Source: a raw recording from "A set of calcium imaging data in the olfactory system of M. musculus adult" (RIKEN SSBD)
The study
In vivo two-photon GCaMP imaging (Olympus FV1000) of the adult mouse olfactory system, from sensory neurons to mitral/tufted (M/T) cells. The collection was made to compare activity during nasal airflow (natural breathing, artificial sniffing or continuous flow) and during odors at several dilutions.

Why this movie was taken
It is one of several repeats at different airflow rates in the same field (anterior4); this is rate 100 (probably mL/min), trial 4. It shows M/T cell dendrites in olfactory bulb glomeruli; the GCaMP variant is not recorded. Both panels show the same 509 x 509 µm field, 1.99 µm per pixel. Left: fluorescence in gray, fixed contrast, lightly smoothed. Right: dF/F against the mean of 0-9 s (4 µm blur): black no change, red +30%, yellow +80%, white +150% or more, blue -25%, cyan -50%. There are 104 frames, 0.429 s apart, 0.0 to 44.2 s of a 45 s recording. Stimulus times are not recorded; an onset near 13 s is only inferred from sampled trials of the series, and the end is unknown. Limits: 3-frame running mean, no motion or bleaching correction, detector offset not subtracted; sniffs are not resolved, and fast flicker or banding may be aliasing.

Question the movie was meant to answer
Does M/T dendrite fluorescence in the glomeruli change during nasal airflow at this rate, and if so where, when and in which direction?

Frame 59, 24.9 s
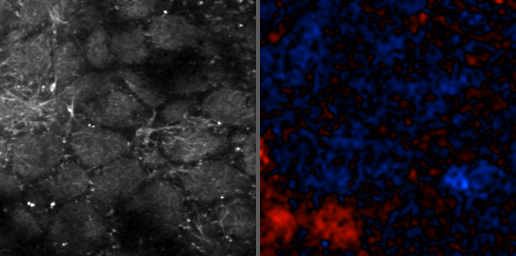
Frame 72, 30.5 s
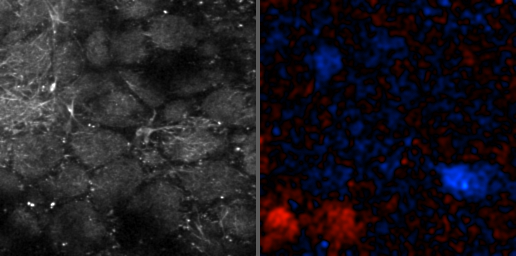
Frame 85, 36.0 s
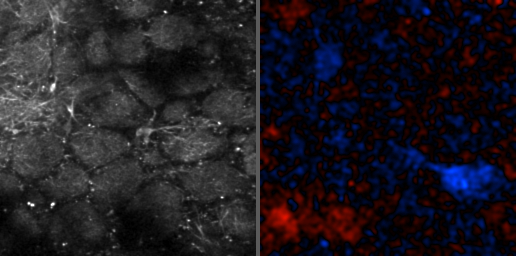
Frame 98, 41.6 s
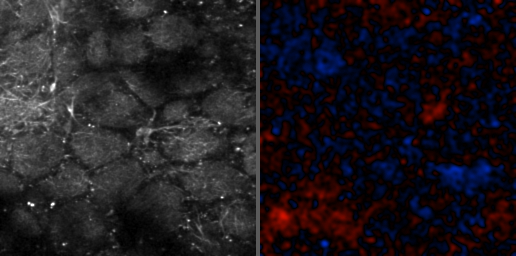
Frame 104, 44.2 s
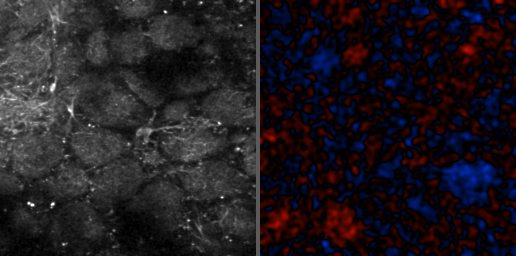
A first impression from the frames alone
A glomerulus that does not join the onset response rises about 11 s later and stays raised. Seen: this glomerulus is a few percent below baseline after onset, crosses baseline near 24.0 s, reaches about +20% by 24.9 s and about +30% at 26-27.5 s, and is still raised at the end. The notes record that the rise recurs at the same time in the other trials. It coincides with the loss of left-edge excitation and an easing of the suppressed glomerulus. Inference: an offset or release-from-inhibition response is plausible. A sensory channel that prefers falling pressure or returning natural breathing would look the same. The stimulus end is not recorded, so offset is a guess. A persistent tail of more than 15 s is not expected of simple rebound and may include focus drift.

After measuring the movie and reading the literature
Glomerulus suppressed by airflow rebounds, probably at offset
One small patch of the mouse smell centre dims during an airflow pulse and then, about 11 seconds after the pulse begins, brightens above its starting level, in all six recordings checked from one field, probably because the air stops, though the stop time was not recorded.

Flow duration was never varied in these movies, and no valve record, breathing trace, no-flow control or sensory-axon movie of this field was available. The offset reading is therefore an inference, and the mechanism is untested.

What is seen is firm. A pulse of nasal air excites most glomeruli at about 13.5 s. The dim lower-left glomerulus instead loses fluorescence, stays low for about 8 s, then rises above its pre-onset level. This happens in 6 of 6 movies at three rates, all of one field. In the reported trial it is 20% below its pre-onset level at 18-21 s and 43% above it at 25-28 s, with half-rise at 24.35 s. The first reader's timing is right; the suppression was understated. A tile search over the whole field picks out the same corner in 5 of 6 movies. The exception is rate 300, where the overshoot at 25-28 s is only 9% and peaks later.

Drift does not explain it: the image moves no more than 0.25 px in this movie. The running mean blurs timing by about 0.4 s but cannot invent seconds-long opposite changes in one glomerulus. A faint field-wide dip and recovery probably adds a small part.

Why offset? In all four rate-100 movies a small residual signal in a strongly excited glomerulus ends at 23.5-24.15 s, and the corner follows 0.2-0.4 s later. At rate 300 the sustained excitation collapses at 24.47 s and the corner follows at 25.44 s. Something outside this glomerulus changes at that time, most simply the end of a roughly 10-s flow. Against this, at 50 and 100 a fixed delay fits equally well, the rate-50 movie shows no ending event, and at rate 300 the lag is longer and a small image shift begins at about the same time.

Release from visible excited neighbours is a poor sole cause: at rate 50 they have largely subsided while the corner is still 29% below baseline. Suppression inherited from sensory axons and inhibition with rebound inside the bulb remain open.

The plateau is not general. Four movies end above their pre-onset level and two below it; fluctuating tonic activity is enough.

The nearest paper opened is PMC3578271: odor-inhibited juxtaglomerular neurons rebound at odor offset in 4 of 7 cells, and 2% of responding glomerular regions were OFF. Left as new is one airflow-only example in M/T dendrites. The probable source paper could not be read. This is a repeatable new case of a known kind.

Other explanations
Rivals A-B concern timing, C-E the mechanism (not mutually exclusive with A-B), F-G artefacts.
A. Fixed delay from onset: about 0.12. For: half-rise 23.8-24.4 s in 5/5 movies at rates 50/100. Against: later at rate 300 (one movie, with frame movement), and residual excitation elsewhere ends at the same moment.
B. Breathing or state change unrelated to flow: about 0.08. Against: same time in 6/6 trials.
C. Release from lateral inhibition by the visible excited neighbours: about 0.15. For: the rise follows the end of neighbour excitation in 5/6 movies, and is latest at rate 300 where that excitation lasts longest. Against: in 50_1 neighbours have largely subsided (main -4%, left edge +14% at 21-23.5 s) while the corner is at -29%. Unseen neighbours are not excluded.
D. Inherited from sensory axons (flow-suppressed or preferring falling pressure/returning breathing): about 0.4. Untested.
E. Sustained inhibition plus rebound within the bulb: about 0.35. Matches PMC3578271 in kind. Untested.
F. Lateral or focal drift: under 0.05 for the step. 100_2 and 100_3 shift about 0.5 px near 30 s without a comparable step; axial drift may still affect tails.
G. Blood-volume or haze change: under 0.05 for the main rise. A faint field-wide dip and recovery exists (a check maps) and probably contributes to both phases.

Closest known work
Nearest: PMC3578271 (opened). Mouse bulb in vivo: odor-INHIBITED, continuously active juxtaglomerular neurons, with rebound above prestimulus firing at offset in 4/7; OFF cells verified with three stimulus durations; of 91 responding glomerular regions 11% inhibited, 2% OFF. Same: suppression with rebound, and offset responses. Left as new: airflow rather than an odor pulse, M/T dendrites, suppression for about 8 s. Their duration test is what is missing here.
PMC4219419 (opened): mitral cells occasionally show off-responses to odor; none in almost 1000 tufted cell-odor pairs.
PMC11908152 (opened): odor-suppressed M/T glomeruli in awake mice; no airflow offset in the passages read.
PMC13116878 (opened): basal glomerular activity depends on nasal airflow; no offset response in the passages read.
PMC3027679 (opened): rat, imposed nasal flow, M/T spontaneous activity modified by flow rate in some cells; no offset response in the passages read.

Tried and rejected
Rejected: drift, noise, bleed from the left-edge glomerulus (it falls while the corner rises), whole-field brightening as the main cause, visible neighbours' excitation as sole cause.
Measurements against the reading: 300_3 overshoot only +9% at 25-28 s and missed by the tile search; 100_2 suppression weakest (-15%, and near 0 against its 0-9 s baseline at 21-23.5 s), with a +33% onset bump; no ending event in 50_1; tails absent in 2/6; baseline drift of about 10% before onset in 100_2, 100_4 and 300_3.
The bottom glomerulus also goes higher late, but at rate 100 it recovers gradually and in 50_1 it does not rise. The right-hand 'suppressed' glomerulus is +24 and +17% at 25-28 s in 100_1 and 100_3, -15% here and -35% in 50_1, so its easing is not a reliable partner. My earlier statement that the step was up to twelve times other steps was wrong; a check supersedes it.

